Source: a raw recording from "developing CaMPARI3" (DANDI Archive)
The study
CaMPARI is a fluorescent calcium sensor that violet light converts permanently from green to red while calcium is high. Its fluorescence also dims reversibly when it binds calcium, opposite in sign to GCaMP. To develop CaMPARI3, CaMPARI1 and candidate variants were expressed in mice with viral vectors and compared by two-photon imaging of living visual cortex.

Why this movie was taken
It is one of many recordings for that comparison, here of CaMPARI1 (local AAV injection; mouse C8, 60 days old, sex unknown) in primary visual cortex after photoconversion. Excitation 950 nm, raw rate 30 Hz. Left: fluorescence; active neurons should darken. Right: same area, fall below each pixel's 85th percentile in units of estimated noise, so dimming is white. Clip 0-39.73 s, 150 frames, 8 raw frames averaged in each (about 0.27 s apart), from raw frames 4280-5479 of 9640; central 492x492 px; smoothed in time and space. The excerpt was placed to include the clearest local dip in the authors' traces, so it is not random. No motion or bleaching correction; movement, bleaching, stray light, vessel shadows and noise can also appear at right. Depth, scale and any stimulus are not given; orientation may be rotated or mirrored.

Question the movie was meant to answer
Does CaMPARI1 fluorescence change over time in this field, and if so where and when?

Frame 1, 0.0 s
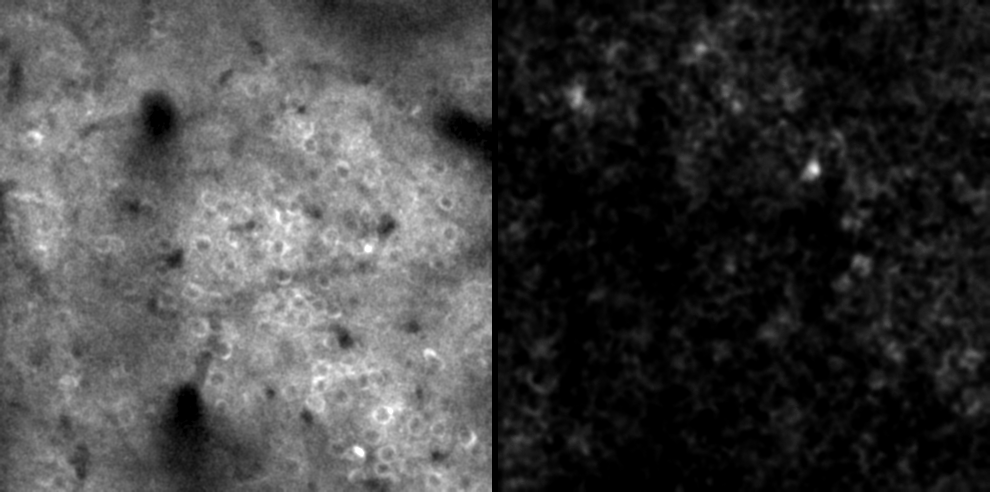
Neurons of the mouse primary visual cortex fill this field, many of them making CaMPARI1 from a viral gene. Most labelled cell bodies appear as rings because the sensor fills the cytoplasm around a dark nucleus, while dendrites and axons too fine to resolve probably supply much of the haze between them. The large dark gaps are probably blood vessels and their shadows, and a few evenly filled, very bright cells may be expressing the sensor at high levels.

When a cortical neuron fires, voltage-gated channels admit calcium, which pumps and exchangers then clear over hundreds of milliseconds to seconds. Calcium binding dims CaMPARI1, so a spiking cell should darken and then recover. Photoconversion has already been done; what is followed now is this reversible dimming of the sensor.

At the start, the tissue as a whole is only a few percent below its bright level, as expected if calcium is low in most cells. Two soma-sized sites stand out: one in the upper tissue, about 23% below its bright level, and one beyond the upper vessel-like gap, about 15% below. Fainter patches, one ring-like, lie below the first. These cells may hold raised calcium already, but one frame cannot separate activity from slow drift, movement or noise; a fall and recovery confined to one cell would favour calcium.

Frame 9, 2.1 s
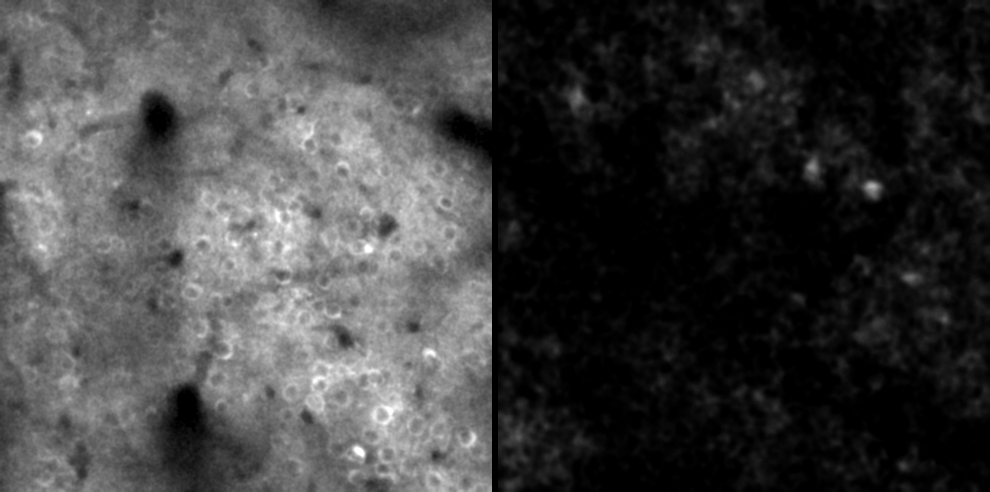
Activity in this patch of cortex appears to be passing between individual neurons rather than rising in all of them together. A soma-sized spot just beside the upper one noted at the start dims from about 0.8 s and is the most strongly dimmed by 1.9-2.1 s, some 18% below its bright level. Calcium has probably entered this cell during a burst of spikes, faster than its pumps can remove it. A smaller, elongated spot below it dims over the same second, is deepest near 1.6 s, then eases slightly.

Meanwhile the original spot brightens gradually, from about 23% to 17% below its bright level. The cell beyond the upper vessel-like gap holds until about 1.6 s and then starts to recover, and the ring-like cell is halfway back, as expected if calcium is being cleared and the sensor is releasing it. Opposite changes in close neighbours argue against movement of the whole field. However, the weak dimming across the background also lessens late on, so part of these recoveries may be a shared change in neuropil, focus or light.

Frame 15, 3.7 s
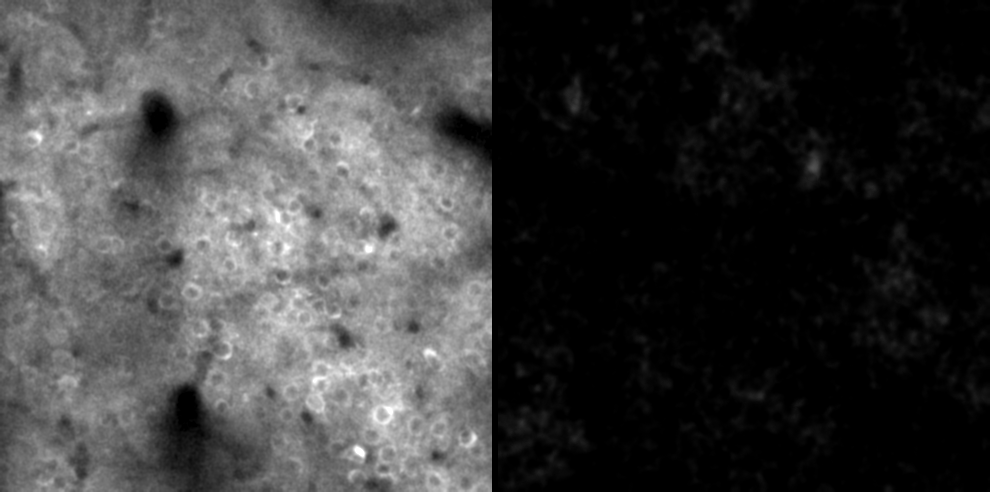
The neuron that was most strongly dimmed at 2.1 s is now well into the recovery of a calcium transient. Its CaMPARI1 brightens steadily from 2.4 s, is less than halfway back by 2.9 s, and by 3.7 s has regained about two thirds of what it lost. Its burst has probably ended, so pumps and exchangers are lowering calcium and the sensor is releasing it. A fall and recovery in one soma-sized spot is the pattern expected of calcium, though the pace also includes the sensor's own unbinding and the movie's smoothing.

The spot beside it, dimmed since the start, recovers much more slowly and is now the clearest one left, still about 12% below its bright level. It may be held down by continued firing, but slow drift or a small shift in focus remains possible. The elongated spot below and the cell beyond the upper vessel-like gap also ease towards their surroundings. Weak dimming lessens across the whole tissue too, so a shared change adds to these recoveries.

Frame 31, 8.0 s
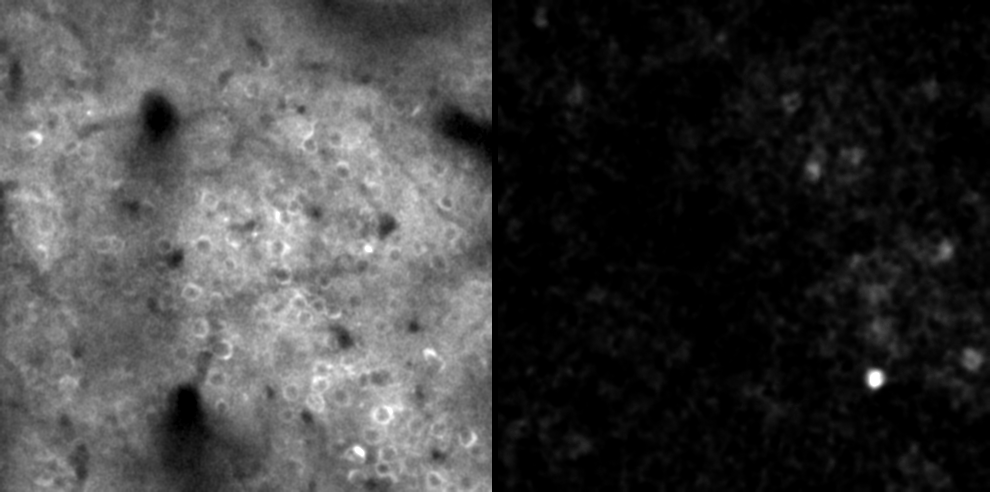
A single neuron in the lower right of the field now has the strongest calcium rise so far. After a quiet spell at 4.5-5.1 s, its soma is barely dimmed at 5.9 s, over 20% below its bright level by 6.7 s and still 27% below at 8.0 s, when it also looks darker in the fluorescence itself. A burst of spikes probably let calcium in faster than it could be cleared. Staying dim for over a second suggests continued firing, though slow clearance or slow release by CaMPARI1 could add to it.

Just before, a compact spot further up dims by about 8% at 5.3-6.4 s and is nearly back by 7 s, a small, brief transient. Two fainter patches between them strengthen from 5.9 s, and a distant cell near the field's corner dims around 6.4-7.2 s, then eases. By 8.0 s a ring-like cell and another soma near the edge have joined, so several neurons are probably active at staggered times. The spot dimmed since the start nearly recovered by 5.9 s and dims again, which weakens steady drift as its cause. Background dimming also rises at 8.0 s, so the weakest changes may be shared neuropil activity, focus or light.

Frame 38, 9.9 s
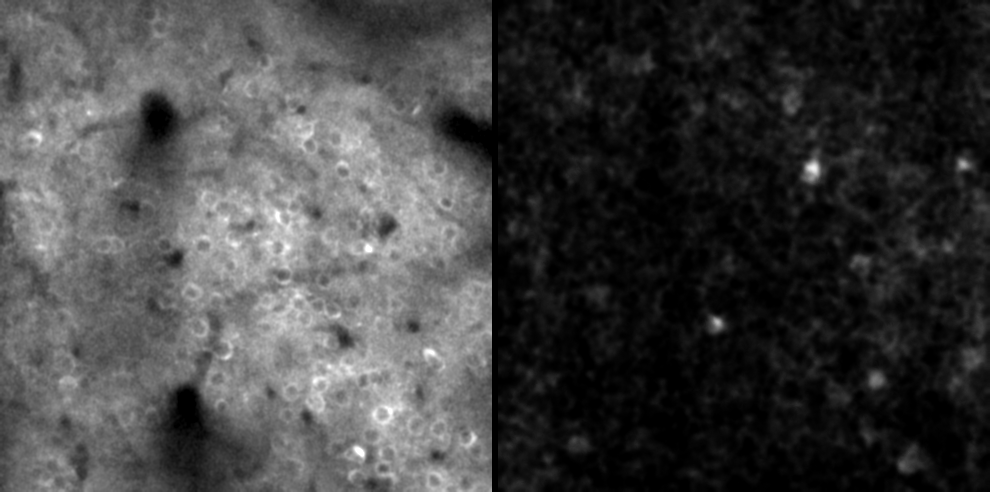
Activity in this patch of cortex is being handed on again: the neuron that dominated at 8.0 s recovers while others take up calcium. Its soma is still strongly dimmed at 8.5 s, clearly brighter by 9.1 s and about halfway back at 9.9 s. Firing has probably slowed or stopped, letting pumps and exchangers lower calcium so that CaMPARI1 releases it. The ring-like cell and the other soma near the edge also ease after about 8.5 s.

A lower-central neuron, far from that cell, starts to dim at about 8.8-9.1 s and another near the right edge at about 9.3 s. Each falls by nearly a fifth within about a second and is clear by 9.9 s, probably after a dense burst of spikes. In the upper tissue, what is probably the spot dimmed since the start deepens gradually to about 25% below its bright level, while its neighbour fades. Repeated firing could explain that slow build-up, but a local focus shift is possible. Weak background dimming spreads late, so the faintest patches remain uncertain.

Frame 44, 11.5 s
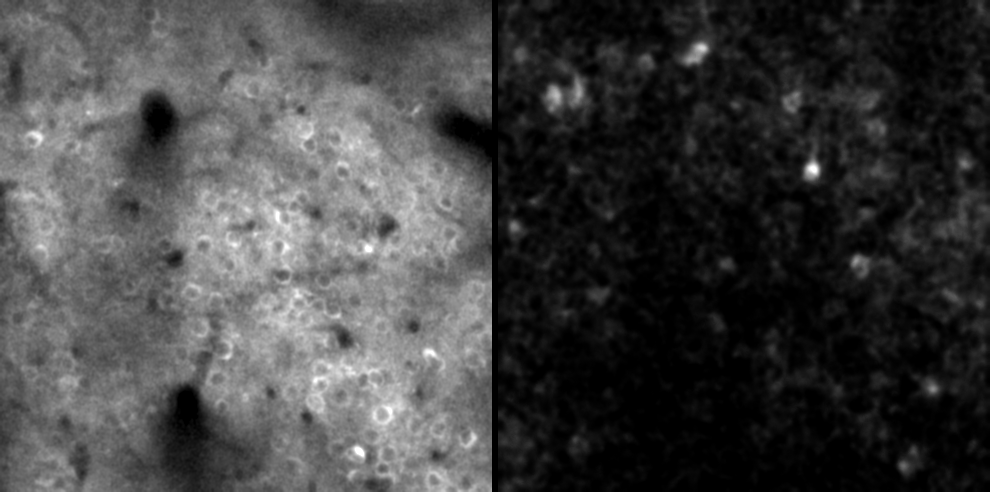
Calcium rises have moved to the upper tissue, while two of the neurons that were rising at 9.9 s are now clearing theirs. Two adjoining patches, one crescent-shaped, and a compact spot nearer the upper edge start dimming at about 9.9-10.4 s, and all are strong by 10.9-11.5 s. The crescent overlaps the site beyond the upper vessel-like gap that was dimmed at the start, so the same cell may be firing again. Their near-simultaneous onset could reflect shared synaptic input, but a local focus shift could also produce paired or crescent shapes. A ring-like cell on the right also deepens gradually.

The lower-central neuron recovers by about a quarter by 10.7 s and by more than half at 11.5 s, as expected after a brief burst. The right-edge cell holds its dimming until about 10.9 s, then eases, perhaps because it fired longer. The long-dimmed upper spot remains strong; a faint thread above it by 10.9-11.5 s may be a dendrite sharing its calcium, though it is close to noise. Background dimming lessens lower down while these upper spots strengthen, which argues against one field-wide cause.

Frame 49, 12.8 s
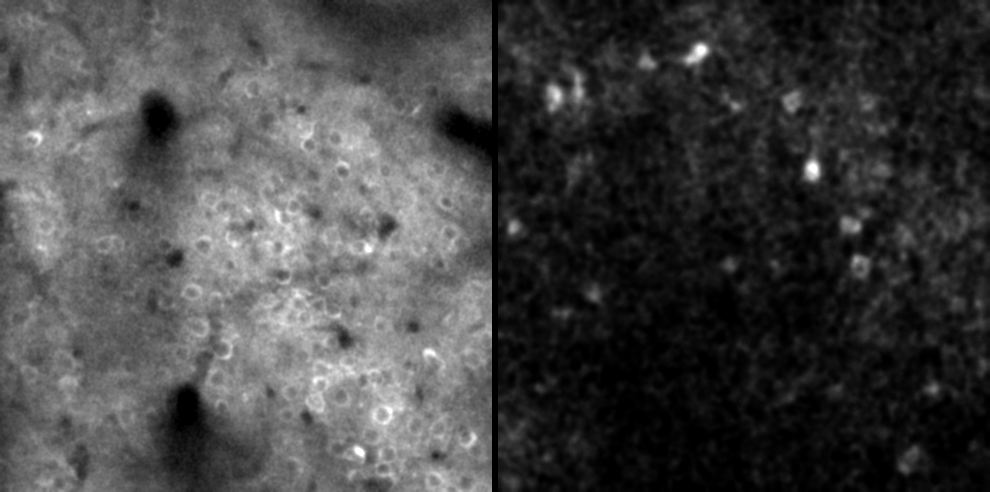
One more neuron joins the active set while most of the upper-tissue cells hold their calcium. Just above the ring-like cell on the right, a soma-sized patch is barely visible at 11.7 s, begins to dim at about 12.0 s and is clear by 12.5-12.8 s, probably as a burst of spikes admits calcium. Its ring-like neighbour hardly changes over the same second, so a local shift in focus is a less likely cause. That neighbour's ring shape fits calcium-bound CaMPARI1 in cytoplasm around a sensor-poor nucleus.

The long-dimmed upper spot and the one near the upper edge stay strong, the latter deepening slightly, while the crescent-shaped patch eases a little. Sustained firing or slow sensor recovery could explain such plateaus, as could a lasting focus change. The thread above the long-dimmed spot persists faintly, modestly supporting a dendrite. A cell toward the lower right edge continues to recover. Weak background dimming rises in the upper tissue, so its faintest new patches remain uncertain.

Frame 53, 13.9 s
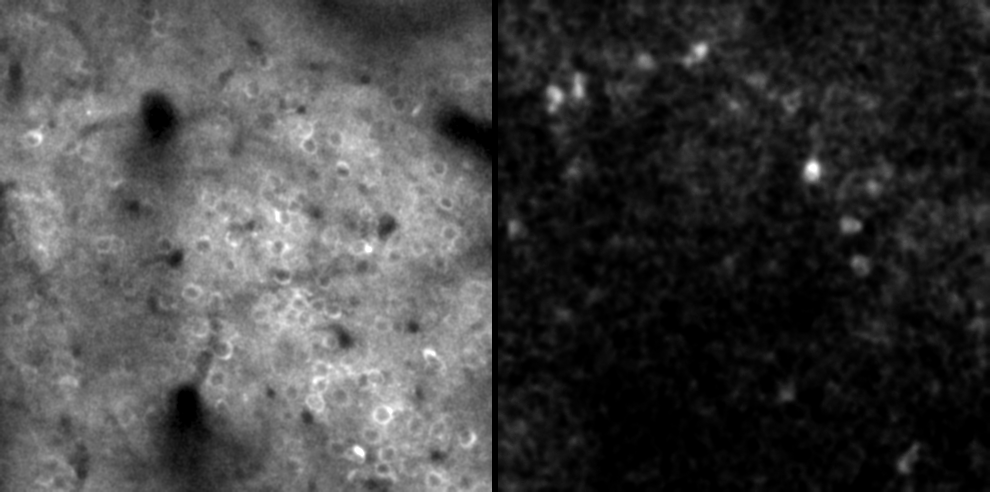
Several upper-tissue neurons are starting to clear calcium, while one keeps its load. The spot near the upper edge brightens from about 13.1 s and has regained roughly a fifth of its dimming by 13.9 s, and a ring-like cell to its right eases with it. Their firing has probably slowed, so extrusion outpaces entry and CaMPARI1 sheds its calcium. The two adjoining upper patches have barely begun to recover.

The long-dimmed upper spot hardly changes, and the faint thread above it persists, again suggesting a dendrite. Continued spiking would explain this plateau, but so would slow clearance or a lasting focus change. On the right, the soma that joined at 12.0 s deepens until about 13.3 s and then eases slightly, while its ring-like neighbour recovers further. Between these and the long-dimmed spot, a weak patch emerges from about 13.3 s, at the site of the neuron that made a transient at about 2 s, perhaps a second, smaller calcium rise there.

The background dims most at about 13.1 s and then begins to brighten, so a shared change contributes to these early recoveries.

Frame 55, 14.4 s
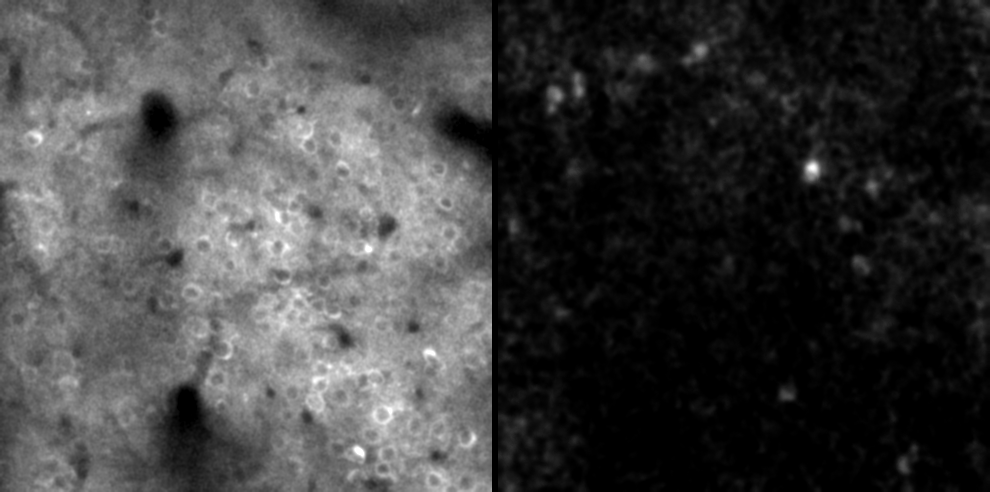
The soma that joined the active set at about 12.0 s is now completing its calcium transient. Its dimming lessens by 14.1 s and is mostly gone by 14.4 s, while the ring-like cell just below eases less and now outlasts it. A rise and fall of about two and a half seconds in one soma fits a burst of spikes followed by extrusion, though smoothing and calcium release by CaMPARI1 also shape that time course.

The two adjoining upper patches and the spot near the upper edge also ease. Background dimming weakens across the tissue at the same time, so part of these recoveries is probably a shared change in neuropil, focus or light. Against that trend, the long-dimmed upper neuron eases only slightly, so continued firing or slow clearance remains plausible. The weak patch that emerged at about 13.3 s also persists, which modestly supports a real calcium rise there.

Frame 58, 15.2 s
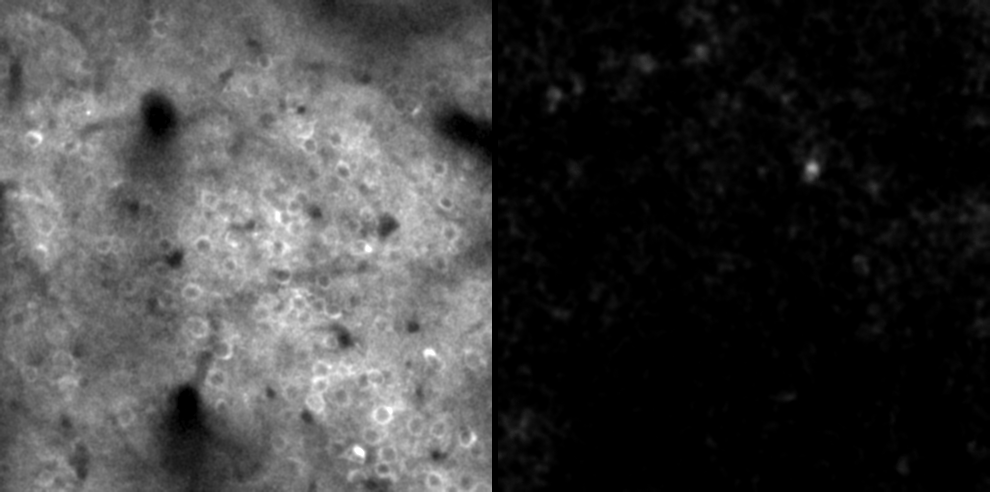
The active set is emptying: every neuron still dimmed at 14.4 s brightens over this interval, and no new calcium rise begins. The long-dimmed upper neuron, which had held its load, now starts to recover, from about 26% to 20% below its bright level, and it remains the clearest cell. Its firing has probably slowed, so that pumps and exchangers finally outpace calcium entry. The lower-central soma and the one near the lower right edge are close to background by 14.9-15.2 s. The ring-like cell on the right and the upper patches keep 7-10% of dimming.

Because haze between the cells fades in step, a shared rise in brightness, from quieter neuropil, blood volume, focus or light, probably accounts for part of this. The upper neuron's larger absolute recovery suggests its own calcium is also falling. The weak patch from 13.3 s fades too, but stays about 5% further below its bright level than its surroundings, so a modest calcium rise there remains likely.

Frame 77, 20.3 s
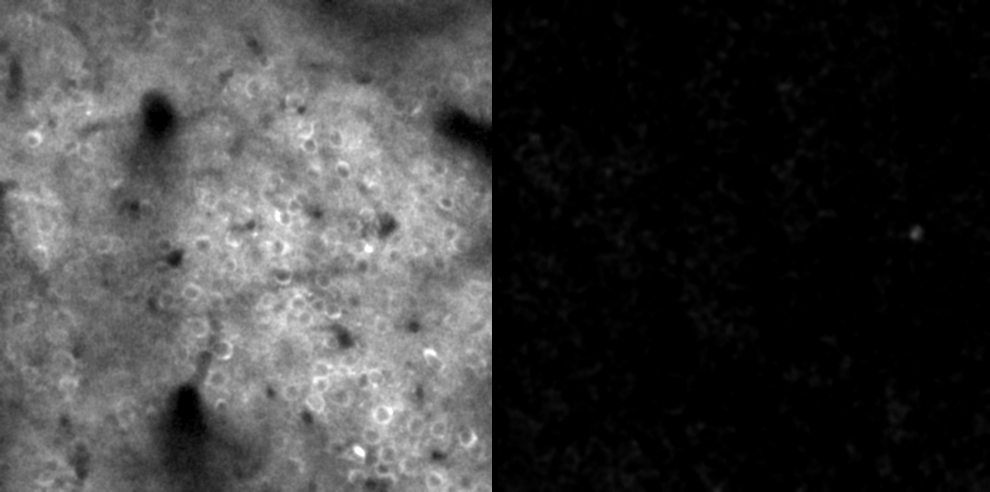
The population enters its quietest spell so far, and then a single new calcium rise begins on the right. The long-dimmed upper neuron completes its recovery: it is 14% below its bright level at 16.0 s, 8% at 16.8 s and back by 17.6 s. Its calcium has probably been cleared and released by the sensor, and this full return argues against permanent bleaching. Shared brightening still contributes, because the whole field gains about 6% between 13.1 and 18.7 s.

At 17.6-18.7 s almost every cell sits near its bright level, apart from a faint streak near the lower right edge that soon fades. A compact spot on the right is barely dimmed at 18.7 s, about 9% down by 19.5 s and held at 20.3 s. It starts while its surroundings stay quiet, so local calcium entry during spiking is more likely than a shared change. The spot is small, so it may be part of a soma or a process. Weak background dimming returns by 20.3 s, without another distinct cell.

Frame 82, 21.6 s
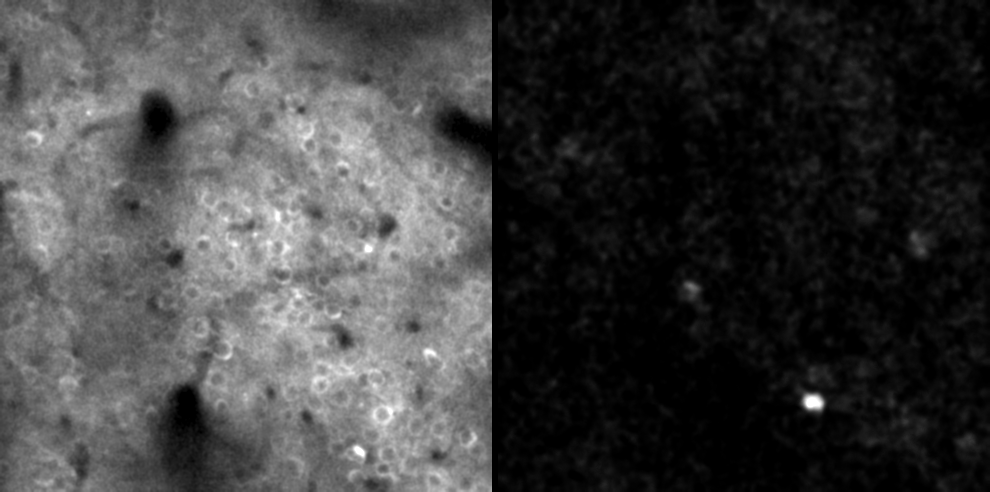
A lower-field neuron, right of centre, now takes up calcium quickly, producing one of the strongest dimmings so far. Its soma is barely dimmed at 20.8 s, clear at 21.1 s and very strong by 21.3-21.6 s, and its bright outline darkens in the fluorescence too. A dense burst of spikes has probably opened voltage-gated channels faster than extrusion can compensate, so more CaMPARI1 binds calcium. The neighbouring somata change far less, which makes movement or a light change unlikely as the main cause.

A ring-like cell nearer the centre starts slightly earlier, at about 20.5-20.8 s, then levels off at a weaker dimming, perhaps reflecting fewer spikes or less sensor. On the right, the small spot from 18.7 s eases until about 21.1 s, then broadens downward into a faint soma-sized patch, so calcium may be rising in the rest of that cell or in a neighbour. Background dimming grows across much of the tissue by 21.6 s, so that broadening is less certain.

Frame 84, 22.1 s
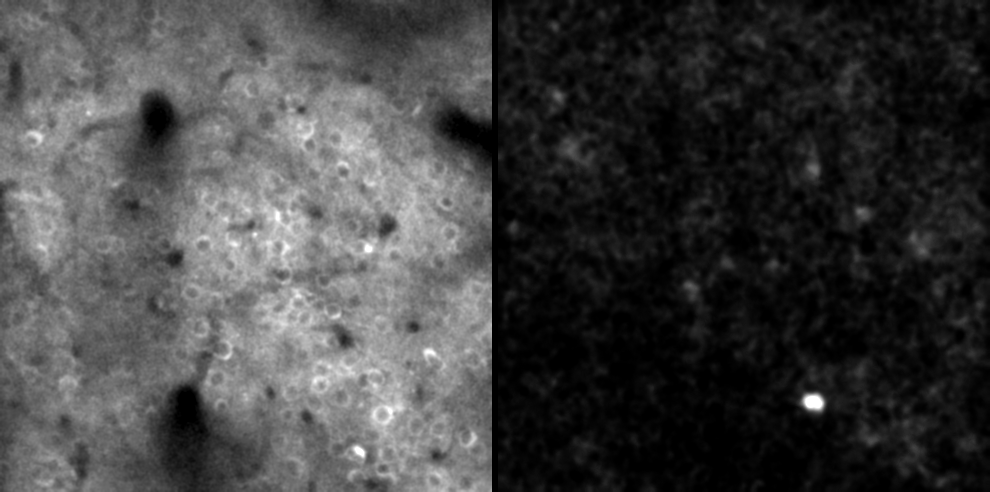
The lower-field neuron keeps its calcium load, staying 22-24% below its bright level from 21.6 to 22.1 s while its neighbours change little. Its spiking has probably continued, with calcium entry roughly balancing extrusion, although slow release by CaMPARI1 could also hold it down for this half second.

The long-dimmed upper neuron, quiet since 17.6 s, is taking up calcium again: an elongated spot at its site goes from about 8% to 14% below its bright level. The left of the two adjoining upper patches, beyond the vessel-like gap, also returns, as does a weaker compact spot above the lower-field neuron. Sites that were dimmed together earlier are therefore dimming together once more, perhaps through shared input.

The ring-like cell nearer the centre eases a little, against a rising background, so its own calcium is probably starting to fall. The faint soma-sized patch on the right persists without strengthening. Background dimming spreads across most of the field at the same time, so shared neuropil activity, blood volume, focus or light could account for part of the weaker changes.

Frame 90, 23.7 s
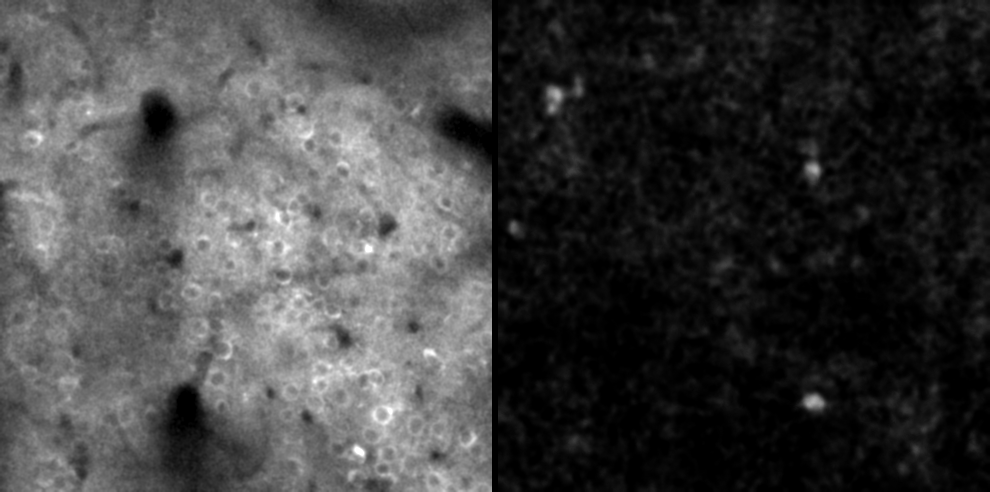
The lower-field neuron now begins to clear its calcium. It stays 22-24% below its bright level until about 22.9 s, then brightens steadily to about 15% below at 23.7 s. Spiking has probably slowed, so extrusion outpaces entry and CaMPARI1 unbinds and brightens.

Meanwhile, cells that were active together at 10-14 s take up calcium again. The long-dimmed upper neuron deepens to about 19% below its bright level by 22.7 s and then holds. The left upper patch beyond the vessel-like gap reaches a similar depth by 22.9 s, and its neighbour returns weakly beside it. A weak spot at the nearby field edge also appears. Repetition at the same sites suggests that these cells share a slow input or state. They fall several times further than the haze and persist while it lessens, so a shared change of light alone is unlikely to explain them, though all began as the field dimmed.

The compact spot, the central ring-like cell and the faint right-hand patch fade along with that haze, leaving their causes uncertain.

